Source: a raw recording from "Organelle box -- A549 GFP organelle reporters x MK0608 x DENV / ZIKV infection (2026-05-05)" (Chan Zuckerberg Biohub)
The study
Live A549 human lung adenocarcinoma cells carry one GFP organelle marker (SEC61B, TOMM20 or G3BP1) and one mCherry virus reporter. Wells combine MK0608, an inhibitor of viral genome replication, or DMSO vehicle with no infection, dengue (DENV) or Zika (ZIKV).

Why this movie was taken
It is one field of 16 in well C2, uninfected with DMSO, a vehicle control; other listed movies show uninfected cells with 30 uM MK-0608. Top left: GFP-TOMM20, mitochondrial outer membrane. Top right: label-free phase, one plane. Bottom left: mCherry pAL40, a DENV infection sensor; from general knowledge, such sensors are anchored in the endoplasmic reticulum and move to the nucleus when cut by viral protease. Bottom right: merge, GFP green, mCherry magenta. Spinning-disk confocal, 0.353 µm per pixel; four frames at 0, 6, 12 and 18 h after the first, so events between frames are unseen. GFP is a maximum projection that may not span the whole cell depth. Fluorescence is reduced in size, with gamma 0.7 and fixed contrast; bright parts can saturate. Bleaching, drift and focus are uncorrected. Fields of one well may overlap and are not independent replicates.

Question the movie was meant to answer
How do the mitochondria, the sensor signal and the cells look over 18 h without virus or drug?

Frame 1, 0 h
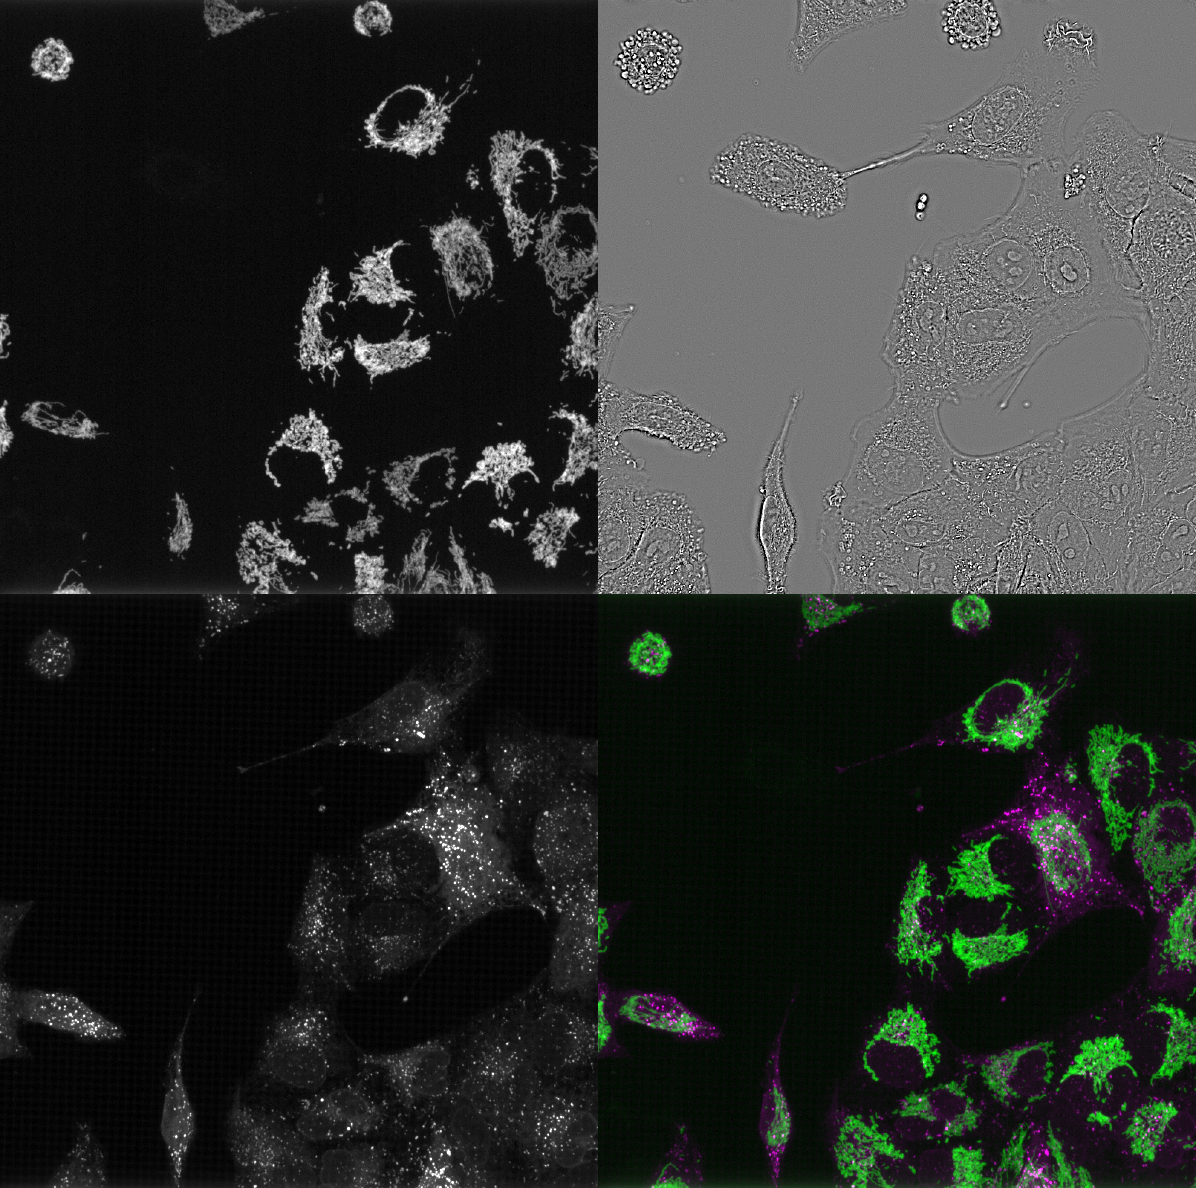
These A549 cells are an epithelial-like lung cancer line, growing here as a partial sheet with a cell-free gap and a few loners at its open edge. GFP-TOMM20, a subunit of the outer-membrane import receptor, outlines mitochondria, whose shape reflects fusion, fission and transport along microtubules. The mCherry sensor should stay out of the nucleus unless a viral protease cuts it, so without virus or drug this field shows how both reporters drift on their own over 18 h.

At the start, most spread cells hold dense networks of threads and short rods, crowded beside or around dark nuclei, often as a crescent on one side, leaving the thin outer cytoplasm nearly empty. The sensor forms a faint cytoplasmic haze plus many puncta, with no clearly filled nuclei. The puncta are probably lysosomes or autophagosomes holding acid-resistant mCherry, or sensor aggregates; no marker here decides.

Expression varies widely: one cell in the sheet is rich in sensor, while an isolated cell visible in phase carries almost no signal from either reporter. The sensor-filled process reaching it belongs to its neighbour. Two rounded cells with beaded surfaces still hold labelled mitochondria; they could be dividing, loosely attached or dying, and one frame cannot say which.

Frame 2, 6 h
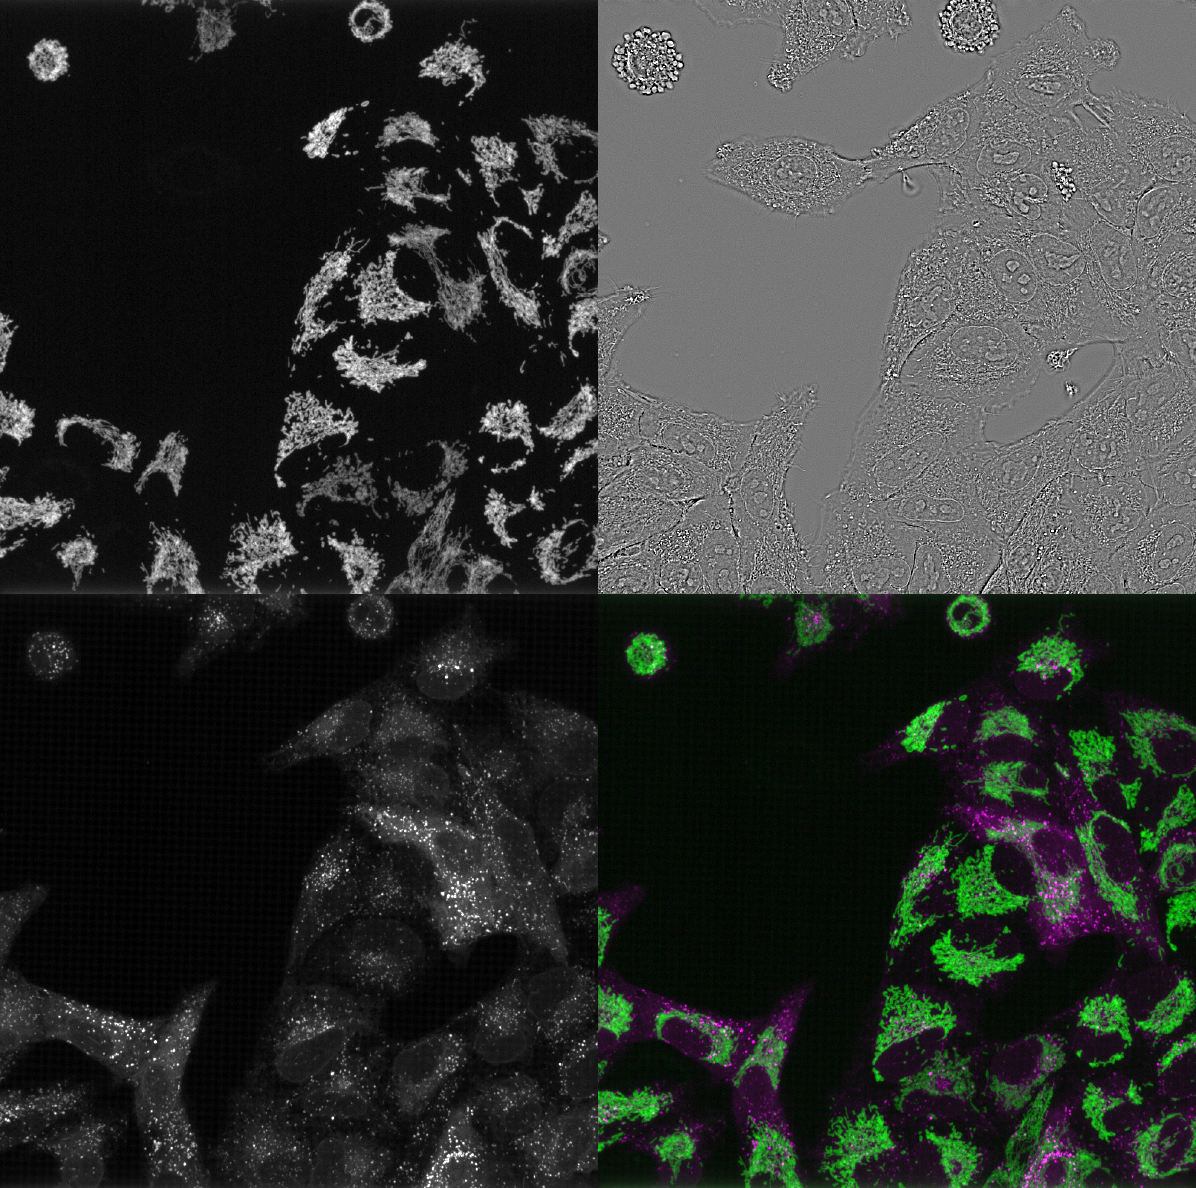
The sheet is spreading and filling its open spaces, as healthy unconfluent epithelial-like cells do: cell-free area falls from roughly 45% of the field to about 30%. Its upper edge is now crowded with cells, the internal gap has shrunk, and cells beside the former spindle-shaped loner form a continuous group with it. Migration, spreading and division could all contribute. Two adjacent cells with matching mitochondrial crescents may be sisters, but no division was caught.

TOMM20 still marks threads and rods, without widespread fragmentation. The networks have rearranged as cells changed shape: the sensor-rich cell has stretched, and its mitochondria lie in two masses beside a single nucleus, still joined by a strand of threads, probably carried by reorganized microtubules.

Sensor puncta persist, clustering beside the nucleus in several cells, which fits lysosomes but does not prove it. Many nuclei carry a smooth haze, in some brighter than the thin cytoplasm around them though dimmer than the puncta. It was already there at 0 h, so without virus it is baseline: sensor in the nuclear envelope, leak into the nucleus, or out-of-focus light.

Both beaded cells remain rounded nearly in place, making ordinary mitosis unlikely, since it usually takes about an hour; arrest or dying remains possible.

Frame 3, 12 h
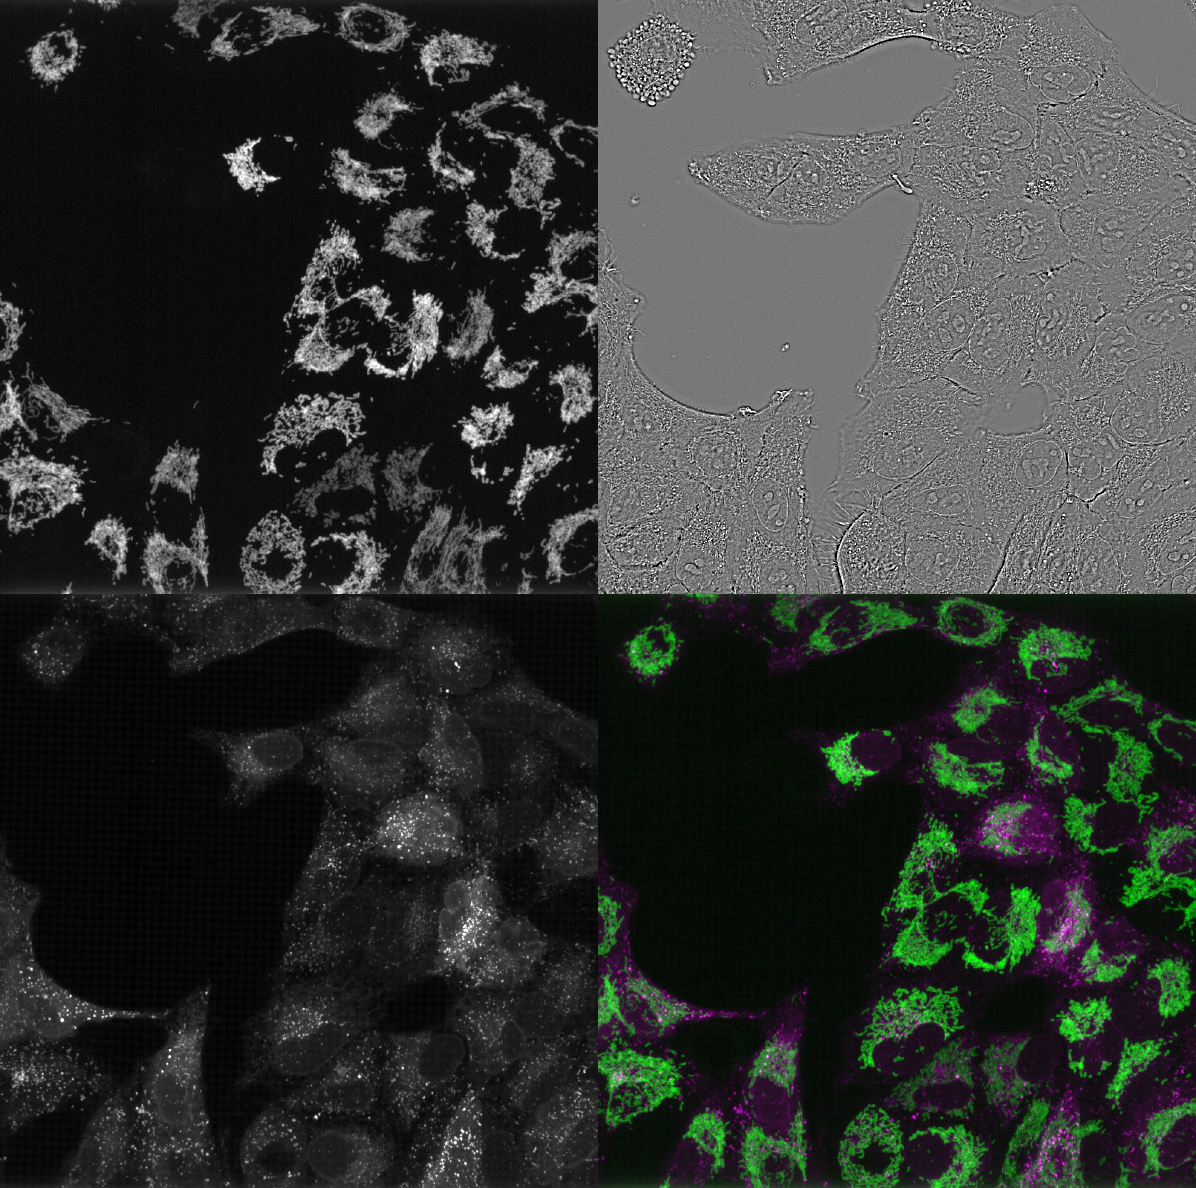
The cells are dividing as the sheet tightens, and cell-free area falls further, from about 30% to about 25%. The almost unlabelled loner, which had one nucleus at 6 h, is now two cells split by a sharp border, each with its own nucleus and both nearly free of TOMM20 and sensor signal. It most likely divided between frames and passed its low expression to both daughters. The TOMM20-labelled neighbour has moved up against this pair in a broad contact.

At the lower edge, another cell has rounded up with retraction fibres. Short, scattered mitochondria surround a clearing with about a quarter of the sensor signal around it, as expected where condensed chromosomes exclude organelles, so it is probably in mitosis.

Where one stretched sensor-rich cell with one nucleus stood, two separate cells share strong sensor and dim TOMM20, probably sisters; one has a lobed nucleus.

The upper edge has joined into a band. One beaded cell has apparently flattened into it, with mitochondria ringing its nucleus, so it was viable. The other is still beaded but has broadened, from roughly 520 to 750 µm², as if starting to spread.

Elsewhere TOMM20 still shows threads and rods. Sensor puncta persist, faint rims around some nuclei fit ER-anchored sensor in the nuclear envelope, and no nucleus clearly fills.

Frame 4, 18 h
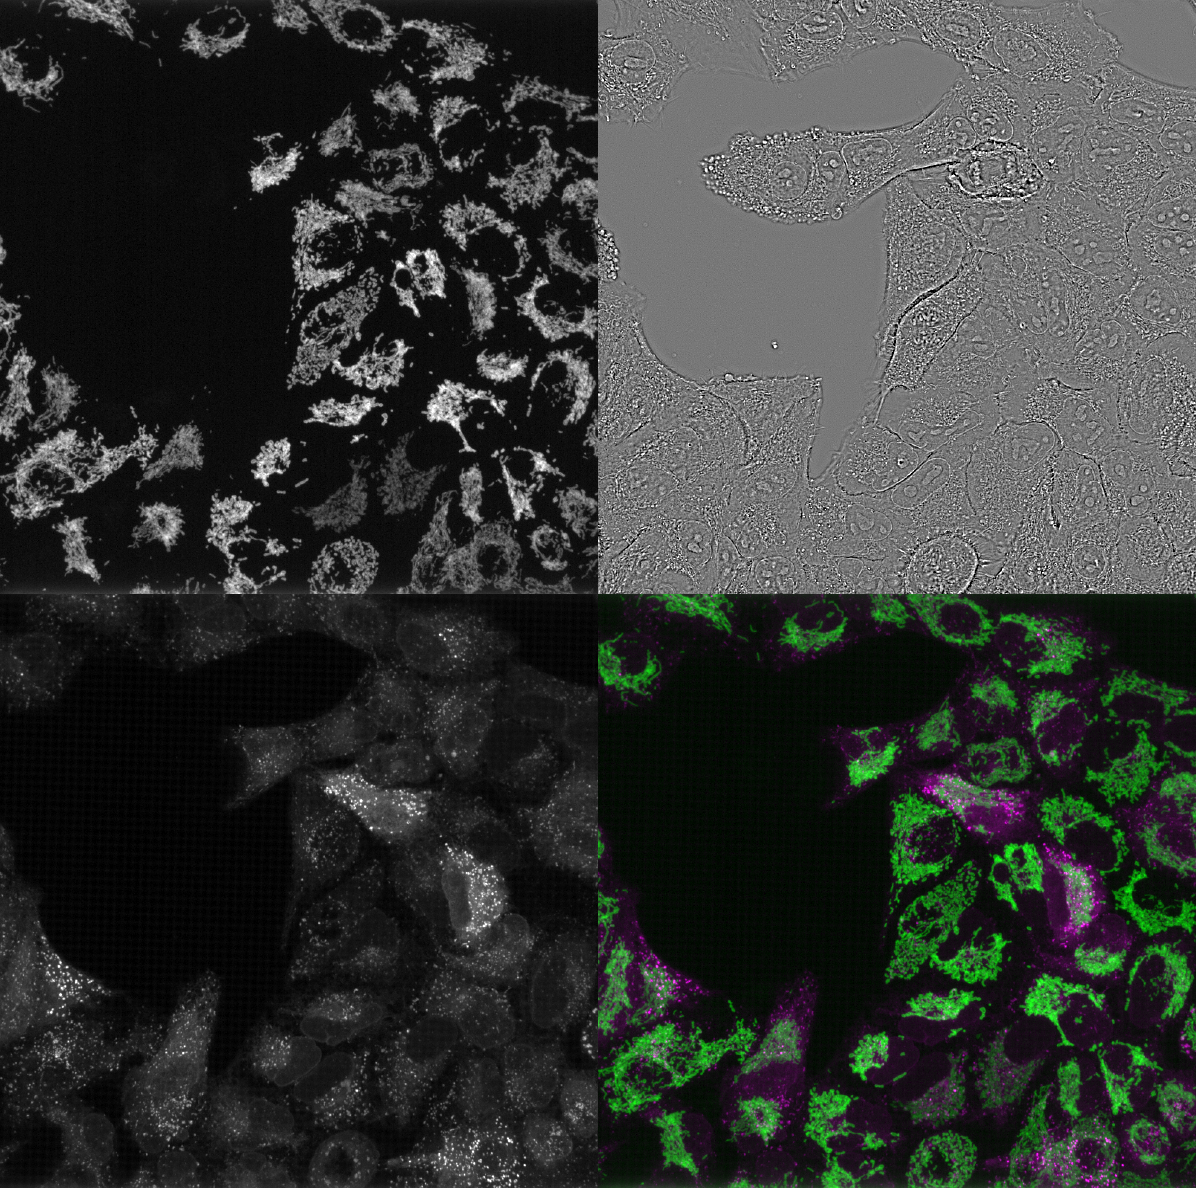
The sheet keeps closing without virus or drug, though more slowly: the internal gap is gone in phase, the cleft between the two lower groups has joined from its base, and the main cell-free space remains open, leaving about a fifth of the field bare.

Division continues. Near the bridge to the unlabelled pair, a thick-bordered cell has two parallel bars about 12 µm apart, with sensor-rich cytoplasm between them and mitochondria around them, probably separating chromosomes in late mitosis. At the lower edge a round cell again has short, scattered mitochondria around a centre nearly free of sensor, probably an earlier mitotic stage. The two sensor-rich cells have moved apart, so they behave as separate motile cells.

The unlabelled pair's outer margin is beaded. The loner's margin was beaded at 0 h too and smoother in between, so beading comes and goes and need not mean detachment.

The last beaded cell has probably flattened: a spread cell with a mitochondrial crescent overlaps its former place. A beaded cell at the left border leaves displacement possible, but beads already showed at that border at 6 h.

Non-mitotic cells keep threads and rods in varying proportions. Sensor puncta persist, and one sensor-rich cell's lobed nucleus is clearly dimmer than its cytoplasm; puncta obscure the other's. Nothing suggests protease-driven relocation.

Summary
A549 cells spread, migrate and divide, closing open space while reorganizing their mitochondria. TOMM20 labels the outer membrane of networks shaped by fusion, fission and microtubule transport. The mCherry sensor, probably ER-anchored, should move strongly to nuclei only after viral cleavage.

At 0 h the cells formed a partial sheet with an internal gap and loners, their mitochondria crowded beside or around nuclei and their sensor in haze and puncta. By 6 h the sheet had advanced and its gap had shrunk. By 12 h the upper edge was a continuous band, one rounded beaded cell had apparently flattened, the unlabelled loner had most likely divided into two unlabelled cells, two sensor-rich cells, probably sisters, stood where one had been, and a rounded cell was probably in mitosis. By 18 h the gap was gone, the sensor-rich cells had moved apart, one cell with paired bars was probably in late mitosis and another round cell looked mitotic. The largest cell-free space stayed open. Mitochondria kept threads and rods throughout, in varying proportions, and no nucleus clearly filled with sensor.

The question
The movie answers this partly. Uninfected, vehicle-treated cells keep labelled mitochondria as threads and short rods, rearranged as cells repack, without lasting sheet-wide fragmentation; scattered short mitochondria stand out in probable mitotic cells. The sensor remains a cytoplasmic haze with puncta, whose density stays at about 40 to 45 per 1,000 µm² of cell area. Many nuclei carry haze near the level of thin cytoplasm from 0 h onward, so weak nuclear signal is baseline; a related sensor also showed no nuclear increase in uninfected cells (PMC9640912). Mean TOMM20 and sensor signal per cell area change by only about 8 to 15%, so neither reporter fades markedly. Cell-free area falls from roughly 45% of the field to 30%, 25% and 20%, fastest in the first 6 h, which argues against widespread death. Another field of the same well also closes and keeps its puncta. Expression varies strongly, and several cells, including the loner and some in the lower group, are almost unlabelled. One field at 6 h spacing cannot give mitochondrial dynamics, function, division rate or well-to-well variation, and without infected cells it cannot show that the sensor responds.

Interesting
First, the beaded round cells may recover. One looks flattened at 12 h; the other broadens at 12 h, and a spread cell overlaps its place at 18 h. They were probably poorly attached rather than dying. Confidence is moderate for both, because displacement between frames is possible. The loner's margin also gains and loses beads. Frames every 10 minutes with a death dye would test this.

Second, rounded cells at 12 and 18 h hold short, scattered mitochondria around a centre that excludes sensor, so they are probably mitotic. In other cells, mitochondria fragment before and during mitosis, through Cdk1-driven activation of Drp1 and loss of the fusion protein Mfn1 (PMC3542011). Confidence is fairly high for mitosis and low for the mechanism. A live DNA dye and Drp1 inhibition would test it.

Third, sensor puncta persist without virus and often cluster beside nuclei. They may be lysosomes, where mCherry fluorescence persists (PMC3931630), or aggregates. Their presence is certain, their identity is not. LysoTracker or LAMP1 co-labelling, plus an autophagy inhibitor, would separate these possibilities.

